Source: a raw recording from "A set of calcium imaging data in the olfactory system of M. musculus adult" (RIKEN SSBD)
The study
In vivo two-photon GCaMP imaging at several stages of the adult mouse olfactory system (sensory neuron cell bodies, their axon terminals in glomeruli, mitral/tufted cells), comparing activity during nasal airflow and during odors at several dilutions.

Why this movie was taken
It is one recording of many in the odor series, not selected for its content. The mouse is living and tracheotomized, with artificial sniffing (one cycle per 0.6 s, inferred). GCaMP3 reports calcium in olfactory bulb mitral/tufted cells (dendrites in glomeruli, inferred). Odor: carvone 1:1000 (dilution inferred from file name). Stimulus times are not recorded; onset at about 55 s is inferred from sampled trials of the series. Both panels show the same 509 x 509 µm field. Left: fluorescence, gray, lightly smoothed. Right: dF/F against the mean of 48-53 s, blurred; black no change, red +30%, yellow +80%, white +150% or more, blue -25%, cyan -50%. 88 frames, 0.429 s apart, 3-frame running mean, 39.9 to 77.3 s of an 81 s recording. No motion or bleaching correction; sniffs are not resolved, and fast flicker or banding may be aliasing.

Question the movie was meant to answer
Does the calcium signal change around the inferred odor time, and if so where, in which direction and for how long?

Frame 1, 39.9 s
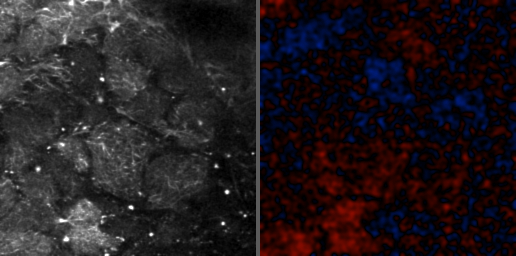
Each rounded territory here is probably a glomerulus about 100 µm wide, filled with the branching apical dendrites of mitral and tufted cells, whose fine GCaMP3-bearing processes can be seen weaving through it. The darker seams between them presumably hold periglomerular cells that lack the sensor. In the mouse bulb, sensory axons expressing one receptor type converge on a glomerulus and release glutamate there. Its sister mitral/tufted cells then depolarize, and calcium enters their dendrites. Local interneurons limit this drive and can suppress other glomeruli, so carvone could produce a mosaic of rises and falls. Artificial sniffing sets when air and odor reach the receptors, and airflow alone can drive some sensory neurons.

The bulb is now in its pre-odor state, about 15 s before the inferred onset. Resting fluorescence differs among glomeruli, which may reflect sensor expression and dendrite density as much as calcium. Compared with the 48–53 s reference, a few glomeruli are modestly higher and others slightly lower, and several of these patches fit glomerular outlines. That suggests ongoing activity shared by the dendrites within a glomerulus, perhaps spontaneous or airflow-driven, although slow bleaching or a small focus shift could contribute. The scattered fine speckle is mostly noise.

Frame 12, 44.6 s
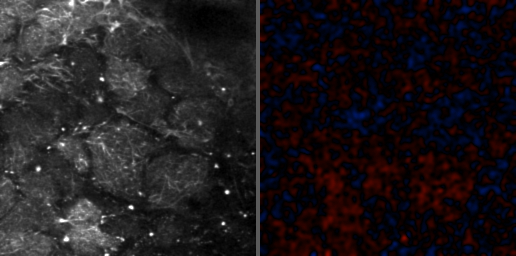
The bulb stays in its pre-odor state, with calcium in individual glomeruli wavering around baseline and no lasting rise or fall. The brightly labelled glomerulus nearest the lower edge was above reference at 39.9 s, back near it about a second later, modestly up again near 43 s, and is only weakly raised now. The bright upper-central glomerulus went from slightly below reference to slightly above it, then returned close to it.

These reversals within a second or so weaken my earlier suggestion of slow bleaching, which would drift one way. Their match to glomerular outlines suggests shared input to sister mitral/tufted dendrites, probably spontaneous or driven by airflow through mechanosensitive sensory neurons. However, the upper and lower glomeruli sometimes swing in opposite directions as broad bands, as expected if a sniff rhythm is aliased by the scan, so this need not be true antagonism or lateral inhibition. Small tissue movement could also contribute. Any carvone response must outlast and exceed this flicker.

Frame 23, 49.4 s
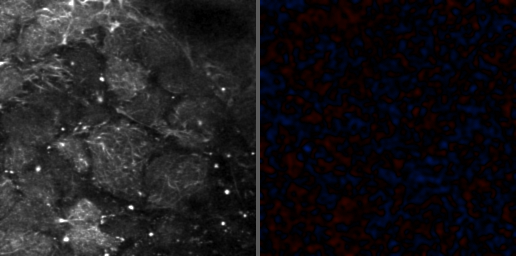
The mitral/tufted dendrites are still in their pre-odor state, and no glomerulus holds a lasting rise or fall. A broad, weak calcium rise across the central glomeruli near 45.5 s is gone within a second. At 47.6 s the large lower-right glomerulus is modestly raised while part of its large left-hand neighbour and a glomerulus at the left edge dip. About a second later those differences have faded, and the small glomerulus beside that neighbour and another further right are briefly up.

The lower-right glomerulus looks modestly raised from 44.6 to 47.6 s, so background activity can apparently persist for a few seconds in one glomerulus. Sister dendrites sharing receptor input, with slow local depolarization, could produce that, but so could aliased sniff-driven input. Simultaneous dips next door need not be lateral inhibition.

The near-uniform quiet at 49.4 s is partly built in, because this moment lies inside the reference window; it does not show that activity stopped.

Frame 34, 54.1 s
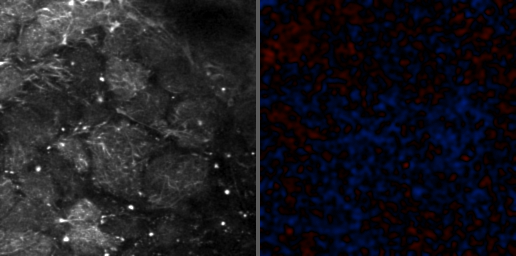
The mitral/tufted dendrites have not yet responded to carvone, which fits an inferred onset near 55 s. Calcium in their glomeruli still wavers within the pre-odor range. The large central glomerulus and one at the left edge rise weakly together at 50.2 s, fall back, and rise again at 53.2 s. By 54.1 s a shallow dip spreads across the central and right-hand glomeruli while the upper-left ones are slightly raised, partly repeating the pattern of 51.1 s.

These near-repeats are 3 s apart, which is seven frames and about five inferred sniffs, so the scan would meet the same sniff phase each time. That favors the aliased, airflow-driven input suggested earlier, probably with different glomeruli peaking at different points in the sniff, but two repeats are not proof. The broad dip at 54.1 s crosses glomerular borders and is no larger than earlier swings, so I would not call it inhibition or an early odor effect.

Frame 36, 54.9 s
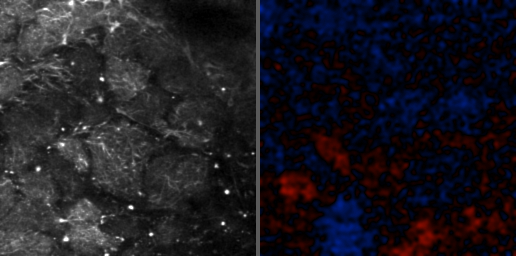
Carvone has probably begun to drive the bulb. At 54.9 s, calcium rises by about 5–10% in the mitral/tufted dendrites of the small glomerulus beside the large left-hand one, in a glomerulus at the lower left, and in a dimly labelled region along the lower right edge. None of these stood out at 54.5 s. Unlike the broad swings before, these rises are patchy and the first two fit glomerular outlines, as expected if receptor-specific sensory input excites particular glomeruli. All of them lie in the lower half of the field, which the raster scan probably reaches last, while the upper half has not changed. The odor may therefore have arrived partway through a frame, so these need not be the most sensitive glomeruli. The running mean also includes the following frame, so the true onset may be slightly later and steeper.

The bright glomerulus nearest the lower edge moves the opposite way, its weak dip of about −4% deepening to −7% within its borders. Interneuron-mediated suppression of tonic activity could do this, as could reduced airflow-driven input. The dip is barely beyond earlier swings, so sniff aliasing remains possible; persistence will be the test.

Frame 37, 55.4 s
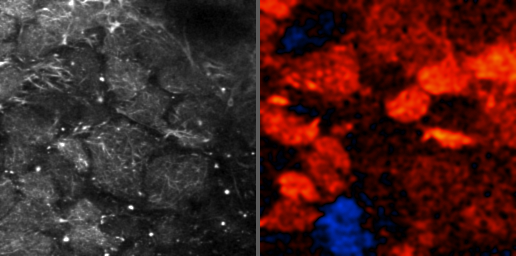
Carvone now appears to drive many glomeruli at once, in the upper as well as the lower half of the field. Within 0.43 s, calcium in mitral/tufted dendrites climbs to roughly +25–40% in several discrete glomeruli: two adjoining ones beside and below the bright upper-central glomerulus, a narrow one nearby, and others toward both sides. This exceeds the earlier swings and largely stops at glomerular borders. The bright upper-central glomerulus and another flanked by responders stay near baseline, while the two largest change only weakly. That mosaic fits receptor-specific glutamate release onto sister dendrites better than aliased airflow or movement.

A thin process rising from one responder brightens with it, probably a dendrite. Farther right, a small ring-shaped cell also brightens, probably a tufted cell body with a sensor-free nucleus.

The bright lowest glomerulus dips further, to about −12%, beside active neighbours. Interneuron inhibition becomes more plausible, though reduced sensory input would look similar. The lower-right-edge region keeps its weak rise and so may also be odor-driven.

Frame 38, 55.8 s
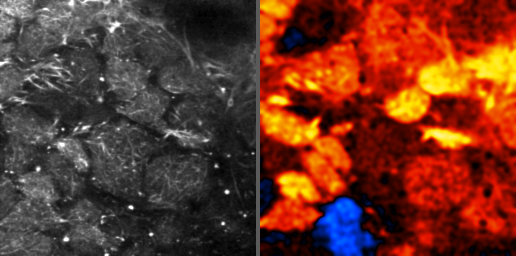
Carvone drive is still building: in the strongest responders, mitral/tufted calcium has roughly doubled within one frame to about +65–85%. These are the glomeruli already active at 55.4 s, including the two adjoining ones, the narrow one and those at both sides. Continued glutamate release, perhaps over successive sniffs, could sustain the climb, though GCaMP3's slow rise and the running mean also stretch a sharper onset.

Weaker recruitment is now visible: the large lower-right glomerulus and the bright upper-central one each reach about +25%, and even the glomerulus between responders (+15%) and the large left-hand one (+11%) rise beyond their pre-odor range. Selectivity is therefore graded rather than all-or-none, as expected if carvone engages several receptors with different affinities. Two thin processes converging on one responder brighten with it, as dendrites entering its tuft would, and the probable tufted cell body brightens further, to about +85%.

The lowest glomerulus sinks to about −22%, locally −30%, still within its borders. This steady deepening since 54.5 s makes sniff aliasing less likely and implies that tonic calcium there is being lost, probably through interneuron inhibition or reduced sensory input.

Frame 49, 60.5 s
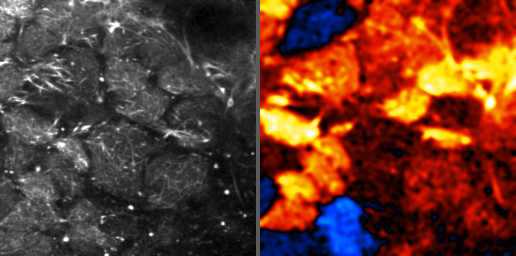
The glomerular map is settling from a broad onset response into a sparser, sustained one, with suppression spreading. Strong responders peak near 56.7–58 s, several above +100%, then ease back but remain near +70–110% at 60.5 s, the left-edge one fading least. In cortical neurons GCaMP3 fluorescence halves in about 0.2 s after brief spiking (PMC3465963), so carvone input, recurrent dendritic excitation or both must continue. The probable tufted cell body reaches +145–150%, the ceiling of the scale, and stays there.

Weak responders peak with them, then fade. The large lower-right glomerulus falls from over +35% to about +19%, the one between responders from near +29% to +10%, and the large left-hand one from +18% to +9%. Receptor adaptation, presynaptic inhibition or growing interneuron inhibition could trim weak drive this way. The lower-right-edge region also rises with the onset burst and then fades.

The lowest glomerulus stays suppressed near −24%, while the upper-left glomerulus and the lower-left corner dip progressively to about −10%. This delayed, glomerulus-shaped loss fits slow inhibition, though reduced sensory input remains possible.

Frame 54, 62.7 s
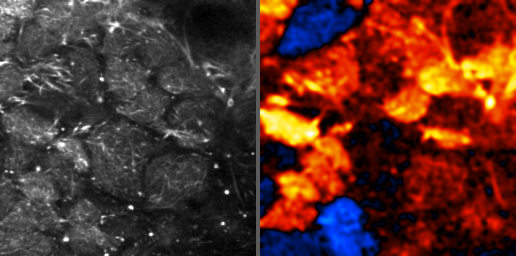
Carvone still drives the bulb, but excitation is slowly running down at different rates in different glomeruli. From 60.5 to 62.7 s, mitral/tufted calcium in the two adjoining responders slips by about a quarter, from near +95% and +75% to +72% and +53%, while the lower-left one loses about a sixth and the left-edge responder about a tenth. The probable tufted cell body begins to ease from its ceiling, to about +130%. The bright upper-central glomerulus, only weakly recruited, falls to about +13%. Bleaching should not act so unequally, so receptor adaptation or presynaptic inhibition of sensory terminals, differing by glomerulus, is more likely. Adaptation inside the bulb is another candidate: in mouse bulb, mitral/tufted output declines over repeated odor presentations while sensory input stays nearly stable (PMC8474650). With no abrupt collapse, odor is probably still arriving.

Suppression holds: the lowest glomerulus remains near −22%, and the upper-left one deepens to about −13% within its borders. Its loss has now lasted seconds beside active neighbours, consistent with sustained interneuron inhibition, though reduced sensory input would look the same. Small dips below the left-edge responder and in parts of the large left-hand glomerulus at 62.7 s are within flicker.

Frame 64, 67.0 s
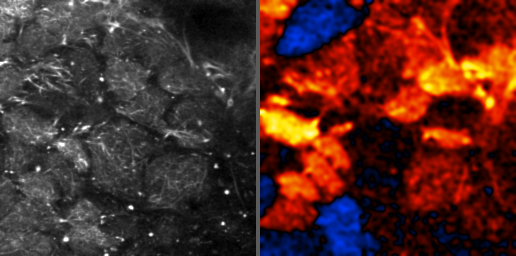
Carvone drive keeps running down gradually, and the decline is steepest in the probable tufted cell body. Its calcium falls steadily from about +130% at 62.7 s to +92% by 67.0 s. Somatic calcium largely follows spiking, so this cell is probably firing less as its glomerular input weakens. The narrow responder slips from roughly +56% to +43%, and the lower of the two adjoining responders fades more than its partner. The left-edge responder remains the most active but also eases, from near +90% to about +77%, so it adapts slowly rather than not at all. Unequal decline again favors glomerulus-specific adaptation or presynaptic inhibition over bleaching. Without an abrupt, shared fall, odor is probably still arriving.

The large lower-right glomerulus keeps a weak, flickering rise near +15–20%, while the region toward the lower right edge fades at 67.0 s. A thin process along this glomerulus's margin stands out from 66.1 s, either one dendrite becoming active or a slight focus shift.

Suppression persists in the lowest and upper-left glomeruli, so whatever removes their tonic calcium has now acted for about 10 s. That requires continuing inhibition or a lasting loss of sensory input. The lowest glomerulus begins to ease in the last frame, from about −20% to −15%.

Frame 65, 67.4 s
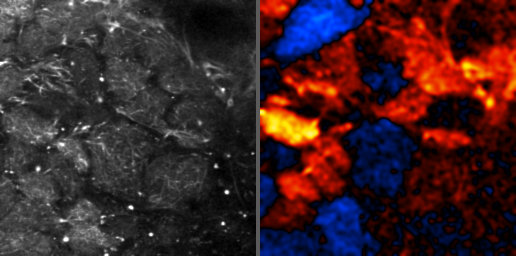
The slow rundown of mitral/tufted calcium has become an abrupt, widespread drop. Within 0.43 s the two adjoining responders and the narrow one each lose about two fifths of their remaining rise, more than they lost over the previous several seconds, and the large lower-right glomerulus sinks from near +17% to +7%. The large left-hand glomerulus, weakly excited at odor onset and near baseline since, falls to about −5% up to its borders. The bright upper-central one drops from about +12% to slightly below baseline, and the suppressed upper-left one deepens to around −23%.

Because strong responders, weak ones and the upper-left glomerulus fall together, adaptation in individual glomeruli is a poor explanation. Carvone may be ending, or shared airflow-driven input may have weakened or been caught at a low sniff phase. The lowest glomerulus goes the other way, its suppression easing further to about −12%, as expected if the drive to its inhibition is also stopping. The dips in weak responders are not clearly larger than pre-odor swings, so persistence must decide. A uniform focus or brightness loss fits poorly, since the lowest glomerulus rises, the left-edge responder loses only about an eighth of its rise, and the probable tufted cell body about a quarter.

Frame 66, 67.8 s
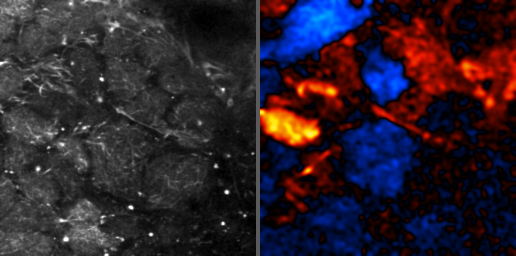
Carvone drive is now probably ending, because the drop continues into a second frame. The two adjoining responders fall to roughly +18% and +8%, the narrow one fades except for thin strands, and the lower-left one loses about two thirds of its remaining rise. The left-edge responder still holds near +60%, so its excitation outlasts the others.

The bright upper-central glomerulus, weakly excited earlier, sinks to about −20% within its borders, the upper-left one deepens to around −28%, and the large left-hand one stays depressed near −10%. Inhibition outlasting excitation could produce this undershoot, as could afterhyperpolarization or lost airflow-driven input. The lowest glomerulus moves the opposite way, recovering from about −12% to −7%. Release from odor-evoked inhibition would do this, which modestly strengthens that reading of its suppression, and one uniform brightness loss cannot explain both directions.

A thin process between the central glomeruli brightens while its surroundings dim, and the tissue does not shift sideways. It is probably a dendrite whose calcium rises as the odor ends, although a small axial focus change could mimic this.

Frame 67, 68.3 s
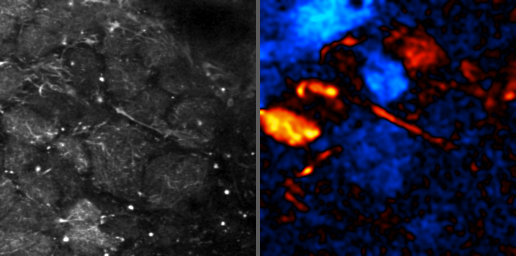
Carvone-evoked excitation is collapsing in most glomeruli, and this third consecutive drop makes odor offset likely, about 12–13 s after the inferred onset. Both adjoining responders are back at baseline. A dimly labelled glomerulus just above them, a moderate responder, falls more slowly and still holds a core near +23%. The probable tufted cell body falls to about +17%, so its firing has probably dropped with its drive. The left-edge responder still holds near +55%. Lingering odorant on high-affinity receptors or prolonged dendritic depolarization could explain that, because GCaMP3 decay should be similar everywhere.

Calcium losses now diverge too. The upper-left glomerulus deepens to around −40% and the bright upper-central one to near −27%, whereas the lowest one nearly reaches baseline and the large left-hand one stays near −11%. Slow inhibition outlasting the odor probably differs by glomerulus, though sniff-driven input may contribute.

The process between the central glomeruli strengthens to about +30–40%. The same process brightens at odor offset in two repeat trials, so an offset-locked calcium rise in one dendrite is more likely than a chance focus shift. Other thin strands do not brighten; they only lose calcium more slowly than the dimming neuropil.

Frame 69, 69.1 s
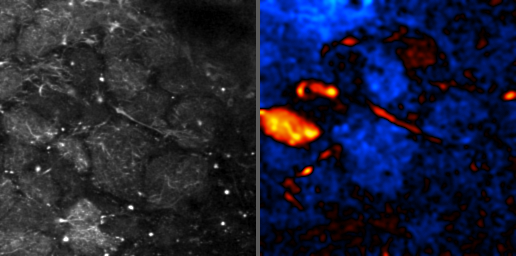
Most mitral/tufted dendrites are returning toward their resting state after the probable end of carvone. The dim glomerulus above the adjoining responders drops from near +23% to about +7%, and the probable tufted cell body no longer stands out from baseline, so its firing has likely returned toward its pre-odor level. The left-edge responder still fills its territory near +50%, with brighter strands above +70%, favoring lingering receptor drive or prolonged dendritic depolarization in that glomerulus.

The deepest calcium losses are now lifting: the upper-left glomerulus recovers from around −40% to −25%, and the bright upper-central one from −27% to about −18%, mostly in the last frame. A brief inhibitory or afterhyperpolarizing undershoot could relax this way, as could returning airflow-driven input. The lowest glomerulus stays near baseline, so its release from suppression holds. Elsewhere new losses appear: a strong responder in the upper-left corner swings from about −14% to −25%, the large left-hand glomerulus reaches −14% and the one between responders −10%. All exceed their pre-odor swings, so a slower post-odor undershoot is probably starting in former responders, strong and weak.

The process between the central glomeruli passes its peak and starts to fade, from about +30% to +21%, as a brief offset response in a dendrite would.

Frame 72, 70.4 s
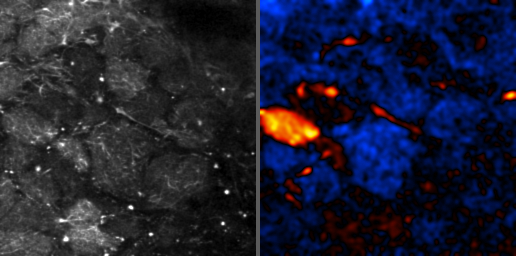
Most of the bulb has left the fast phase of odor offset, and its deepest calcium losses are lifting. The bright upper-central glomerulus rises from about −18% to near −9%, mostly by 69.6 s, while the upper-left one recovers more gradually, from about −22% to −7%. Fading inhibition, afterhyperpolarization or returning airflow-driven input could each explain this. The dim glomerulus above the adjoining responders sinks to baseline.

The left-edge responder stays level near +50% about 3 s after the drop began. Its excitation therefore outlasts what GCaMP3 decay should explain, probably through lingering receptor drive or prolonged dendritic depolarization.

The large left-hand glomerulus stays near −13%, filling its borders throughout. This persistence suggests a real, modest undershoot after odor, though slow drift could contribute.

The thin processes now behave differently from one another. The one between the central glomeruli fades from about +21% to +12%, a hooked strand at the left weakens too, while a short process at the right edge brightens further. One small focus shift would not easily produce both, which favors separate calcium time courses in individual dendrites.

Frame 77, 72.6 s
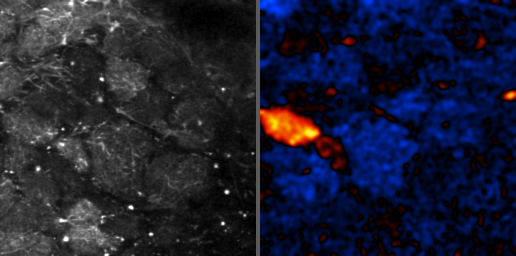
Most of the bulb is now close to its resting state, while one glomerulus stays active about 5 s after the drop began. The left-edge responder still fills its borders near +45–50%, losing only about a tenth in 2 s. So slow a decline needs continuing calcium entry, probably from odorant lingering on sensitive receptors or from prolonged dendritic depolarization among its sister cells. The small glomerulus beside the large left-hand one, among the first seen to respond, keeps a faint rise near +5%, perhaps a smaller version of the same persistence.

The upper-left glomerulus is near baseline, with a faint rise in part of that region, so its suppression has largely lifted. The large left-hand glomerulus recovers only slightly and remains about 11% low, and the lower-left responder now slips from baseline to about −11%, a late undershoot after strong excitation. A shallow deficit of about 4% across much of the field suggests bleaching or drift contributes.

Thin processes between the central glomeruli and farther up fade over 2 s, while one at the right edge does not. Calcium clearing at different rates in different dendrites explains this better than tissue easing back into focus.

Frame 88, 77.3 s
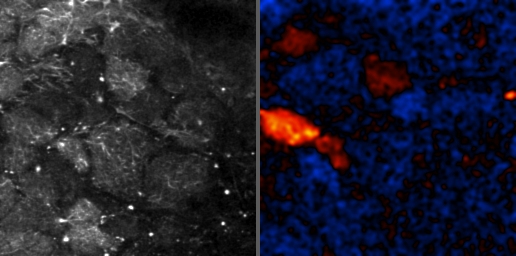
The bulb is back to resting-type fluctuations except for one glomerulus still excited about 10 s after the drop began. Calcium in the left-edge responder's mitral/tufted dendrites eases from near +45% to about +35% and still fills its borders. This slow decline fits gradual clearance of odorant from sensitive receptors or slowly fading dendritic depolarization; the recording does not show its end.

The large left-hand glomerulus stays about 10% low until 75.2 s, then recovers to between −8% and −4%, close to the shallow deficit of the whole field. Bleaching would not reverse, so its dip was probably mostly a slow undershoot, though drift in focus could also reverse.

At 77.3 s the bright upper-central, upper-left and small responding glomeruli rise together to about +6–11%, after being lower at 76.4 s. Their borders suggest real synaptic input, probably spontaneous or airflow-driven, perhaps with rebound in the first two, which were previously suppressed. One frame of pre-odor-sized change cannot show a renewed carvone response.

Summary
In the mouse bulb, sensory axons carrying one receptor type excite sister mitral/tufted cells within a glomerulus, and local interneurons restrain that drive. GCaMP3 reports the resulting dendritic calcium.

From 39.9 to about 54 s, glomeruli only wavered around baseline, probably through spontaneous or airflow-driven input, with some sniff aliasing. The first rises appeared at 54.9 s only in the lower field, probably because the raster scan reaches it last, and across the field by 55.4 s. Strong responders peaked near 56–58 s, several above +100%, then slowly ran down, while weak responders faded sooner. The lowest glomerulus lost calcium with onset, reaching roughly −24%; the upper-left one followed over seconds to about −13%. Interneuron inhibition or reduced sensory input could explain both.

From about 67 s most excitation collapsed, probably because carvone ended. The lowest glomerulus recovered within about 1.5 s, whereas the upper-left and bright upper-central ones dipped to about −40% and −27% before recovering over several seconds. The left-edge responder remained active through 77.3 s.

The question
Yes, calcium changes around the inferred odor time. Discrete glomeruli begin rising at 54.9–55.4 s, strengthen by 56–58 s and stay raised until about 67 s, roughly 12 s. The 62.7 s frame shows the mosaic: strong rises at the left edge, lower left and upper right, with losses in the upper-left and lowest glomeruli. Most excitation is gone by 69.1 s, but the left-edge rise outlasts the movie.

The movie answers where, in which direction and for how long clearly for the strong responses, but only partly for the weakest ones and for the left-edge duration. Two repeat trials of this field show nearly the same map, suppression and offset pattern, with onset and offset within about half a second, so the changes are locked to the stimulus schedule. Without recorded stimulus times or a blank trial, attribution to carvone rather than a scheduled airflow change still rests on timing and pattern.

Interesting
1. The left-edge responder adapts slowly and is still near +35% about 10 s after the drop began; it persists in both repeats and is back at the same resting brightness before odor in every trial. Odorant lingering on sensitive receptors or prolonged dendritic depolarization could sustain it. I am confident of the persistence, not the cause. Imaging its axon terminals, with longer recordings and weaker carvone, would separate input from dendritic mechanisms.

2. Calcium losses follow different time courses: the lowest glomerulus falls early and recovers at offset, while the upper-left one falls late and deepens at offset, when the bright upper-central one, weakly excited earlier, undershoots. Distinct inhibitory circuits or lost airflow-driven input are possible. I am confident of the timing, which repeats in all three trials. Recordings with GABA receptor blockade, and with airflow stopped, would test this.

3. One thin process between the central glomeruli brightens just as excitation collapses, peaks near 68.3 s and fades by 72.6 s. It does so at offset in both repeats too, without sideways tissue movement, while other strands follow different time courses. An offset response in a single dendrite is therefore more likely than a chance focus shift, with moderate confidence; a stimulus-locked axial movement is not excluded. A calcium-insensitive second fluorophore or volumetric imaging would decide.

